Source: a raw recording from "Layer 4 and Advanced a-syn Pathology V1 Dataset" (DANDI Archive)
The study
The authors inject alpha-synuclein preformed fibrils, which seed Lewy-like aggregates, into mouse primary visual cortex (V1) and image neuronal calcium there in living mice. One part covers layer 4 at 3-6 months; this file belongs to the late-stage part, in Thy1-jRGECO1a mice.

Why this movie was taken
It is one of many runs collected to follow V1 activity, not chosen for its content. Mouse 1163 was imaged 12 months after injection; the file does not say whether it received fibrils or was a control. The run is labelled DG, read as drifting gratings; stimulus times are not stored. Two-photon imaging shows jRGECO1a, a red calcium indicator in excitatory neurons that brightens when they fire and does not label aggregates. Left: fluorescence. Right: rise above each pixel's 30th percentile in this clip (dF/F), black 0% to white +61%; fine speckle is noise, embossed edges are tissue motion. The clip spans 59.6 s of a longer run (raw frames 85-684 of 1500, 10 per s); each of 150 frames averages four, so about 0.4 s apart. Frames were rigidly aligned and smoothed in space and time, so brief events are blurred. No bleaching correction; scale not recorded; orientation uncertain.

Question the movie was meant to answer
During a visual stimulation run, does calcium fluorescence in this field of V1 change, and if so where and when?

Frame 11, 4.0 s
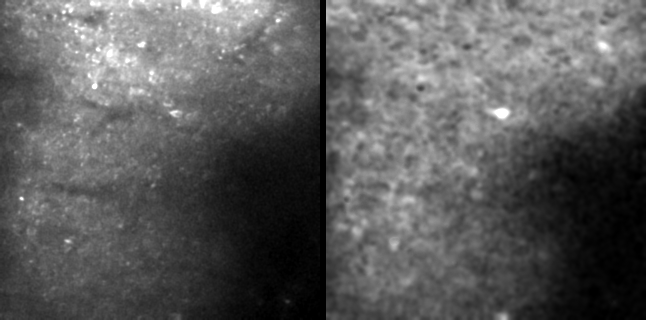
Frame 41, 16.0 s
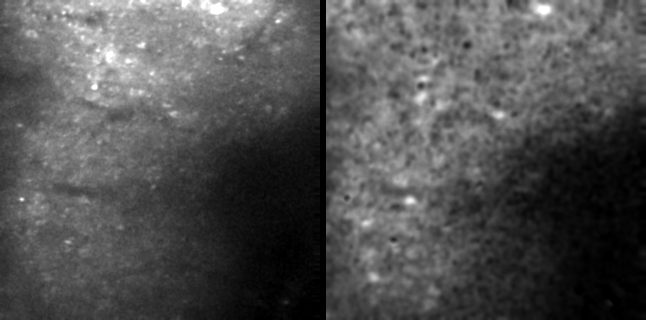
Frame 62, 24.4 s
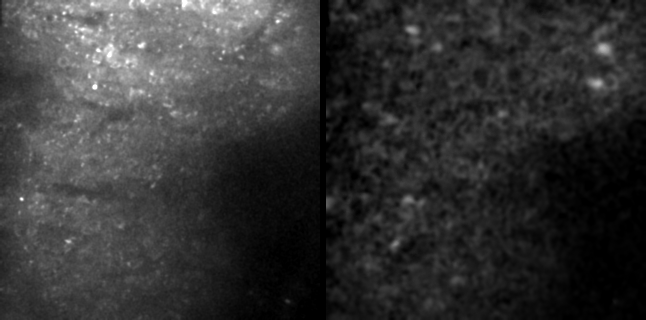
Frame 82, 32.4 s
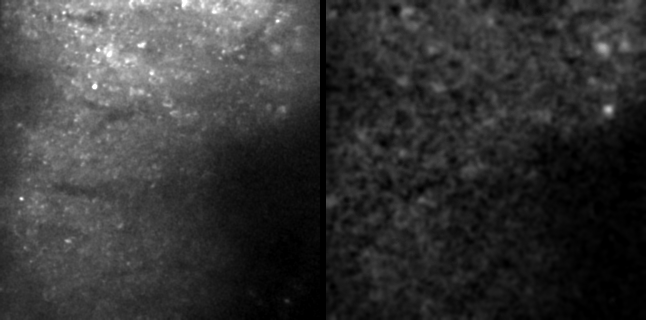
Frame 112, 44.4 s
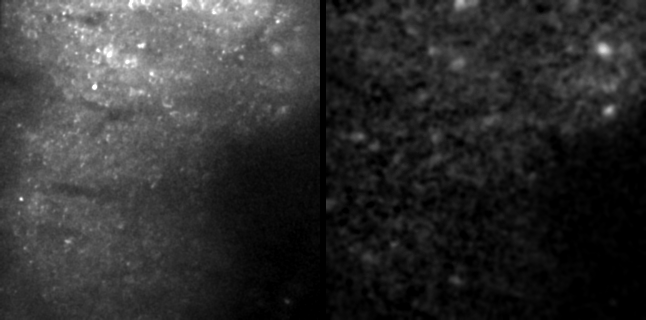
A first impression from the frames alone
Two distant neurons seem to be recruited in the same subset of surges. Seen: the neuron bright at 4.0 s is strong near 4.4-4.8, 16.8 and 28.8 s, with weak spots at its position at 24.4, 37.2 and 49.2 s. A compact mid-field spot at one fixed position appears near 4.8, 16.0-16.8, 24.4-25.2, 28.8, 37.2 and 49.2 s. Both seem absent or weak near 20.4, 32.4, 44.4 and 52.4 s. They do not match fully: the border neuron also fires at 8.4 s and faintly at 40.8 s, without a clear partner. Inference: with no overlap in position, shared membership suggests a co-tuned or coupled ensemble selected by stimulus identity. The notes describe selectivity cell by cell but not this pairing. The match is read from sampled frames and few events, so chance remains possible.

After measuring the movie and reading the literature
Two distant neurons share five of fourteen surges
Two separate nerve cells in mouse visual cortex lit up together in 5 of 14 activity surges in one minute of one movie, but a match this good turns up somewhere by chance in half or more of shuffled data sets, so it is no evidence of a special link.

What could not be tested comes first: there is no stimulus log, only 600 of 1500 raw frames (14 full surges) are available, and none of the 5 other movies shows this field. Stimulus selection, coupling and any fibril effect are therefore untested.

Seen. The field brightens about every 4 s and single cells join only some surges. Border neuron A and mid-field neuron B, about 125 px apart, are both real responders well above noise, and share 5 of 14 surges; A joins 7, B 6. The first reader's outline holds, but A is strong, not faint, near 36.4 and 48.4 s, fires at 8.4 and 56 s without clear B, and is marginal at 24.4 s when B is strong.

Counts against a special pairing. Amplitudes correlate at only r=.32, p=.14; four other ROI sizes give p=.11-.12. Higher correlations occur in 68 of 253 pairs. The overlap has uncorrected p=.03-.05, but some pair this good appears in 50-79% of shuffles and some partner of A in 8-25%. On the other side, more pairs match this well than expected (3-7 against 0.7-1.5), so shared structure exists in the population.

Inferred causes. Chance plus choice by eye is the leading account (about 45%). Overlapping visual preference (about 30%) gains some support from surge patterns resembling those 32 s later: p=.013 without A and B, .09 across lags, but .07 frame by frame in this movie; it recurs in 505, not in 501, 573 or the spontaneous movie. Shared gain (about 20%) is supported by A following the other cells at r=.59, with A-B falling to .21 when that is removed.

Could processing have made it? Averaging four frames and 1-2-1 smoothing blur over about 1.6 s, shorter than the 4 s spacing, so they do not readily create membership; they do blur latency. The excerpt matters more: 14 surges leave chance open. Neuropil division removes the common surge. In-plane shifts are at most 0.3 px, but A's amplitude tracks a slight loss of structural similarity (r=-.54), so a focus contribution at A is not excluded.

Nearest known: PMC4040453 found tuning similarity in mouse V1 independent of distance; PMC8376248 describes V1 ensembles. Nothing new remains beyond one unproven example. The full run with the stimulus log would decide.

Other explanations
(1) Partly overlapping visual preference, about 30%; stimulus identity untested. For: surge patterns resemble each other 8 surges (32 s) later, as a repeating 8-stimulus order would give; with A and B left out p=.013, .09 across 10 lags. The same lag is best in 505 (a check p<1/1000; frame-based .002, familywise .048). A and B repeat at that lag at r=.43 and .58 from 6 surge pairs; folded similarity .59, 86th percentile. Against: frame-based test in this movie p=.07, familywise .38; no 32 s peak in 501, 573 or 462; 571 peaks at 36 s; same-surge A-B correlation in the first six surges is .05 and .66 in the last six; cross-cycle .23 and .86; no similarity at lag 4, where opposite directions of an ordered set would fall. (2) Shared gain or arousal, about 20%. For: A follows the mean of other cells at r=.59, B at .28, and removing it leaves A-B r=.21. Against: B skips the large 8.4 s surge and joins the small 24.4 s one. Running and pupil not recorded. (3) Specifically coupled ensemble, about 3%: no test here separates it from co-tuning, and neither cell is the other's best partner. (4) Focus, motion or neuropil artefact, about 2%: in-plane shift <=0.3 px and neuropil divided out; against dismissal, A's amplitude follows loss of structural similarity at r=-.54.

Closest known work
Nearest: PMC4040453 (opened): mouse V1, 8 grating directions, 10 repeats; signal correlation and preferred-orientation difference did not depend on distance. Same: distant cells sharing grating responses are expected. Differs: OGB dye, anaesthetised, known stimuli. Nothing in our pair is left as new beyond being one more, statistically unproven, example. PMC8376248 (opened): coactive V1 ensembles tested against shuffles; differs: GCaMP, healthy mice, many cells, known stimulus. PMC8643497 (opened): fibril-seeded mice, S1, raised pairwise correlation during whisking; differs: region, striatal injection, controls. PMC11015011 (abstract only): stimulus-related ensembles in awake visual cortex. PMC5519560 (abstract only): neuropil responses to gratings and widespread shared noise.

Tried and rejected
One shared optical source: rejected, since B is silent at 8.4 s when A is maximal. In-plane motion: rejected. Focus change: not fully rejected (A r=-.54). Every-third-surge rule: lag-3 similarity .03, p=.05 here, p=.12 in 505; both cells fail at 40 s in B's case and are weak in A's; not adopted. The 32 s repeat looked strong (p<1/1000) and weakened to p=.013 with slightly different peaks and A, B left out, and to p=.07 frame by frame: suggestive only. Excess of r>.7 pairs in this movie (11 vs 2.7, p=.002; 6 vs 2.3, p=.02 after gain removal) does not include A-B.

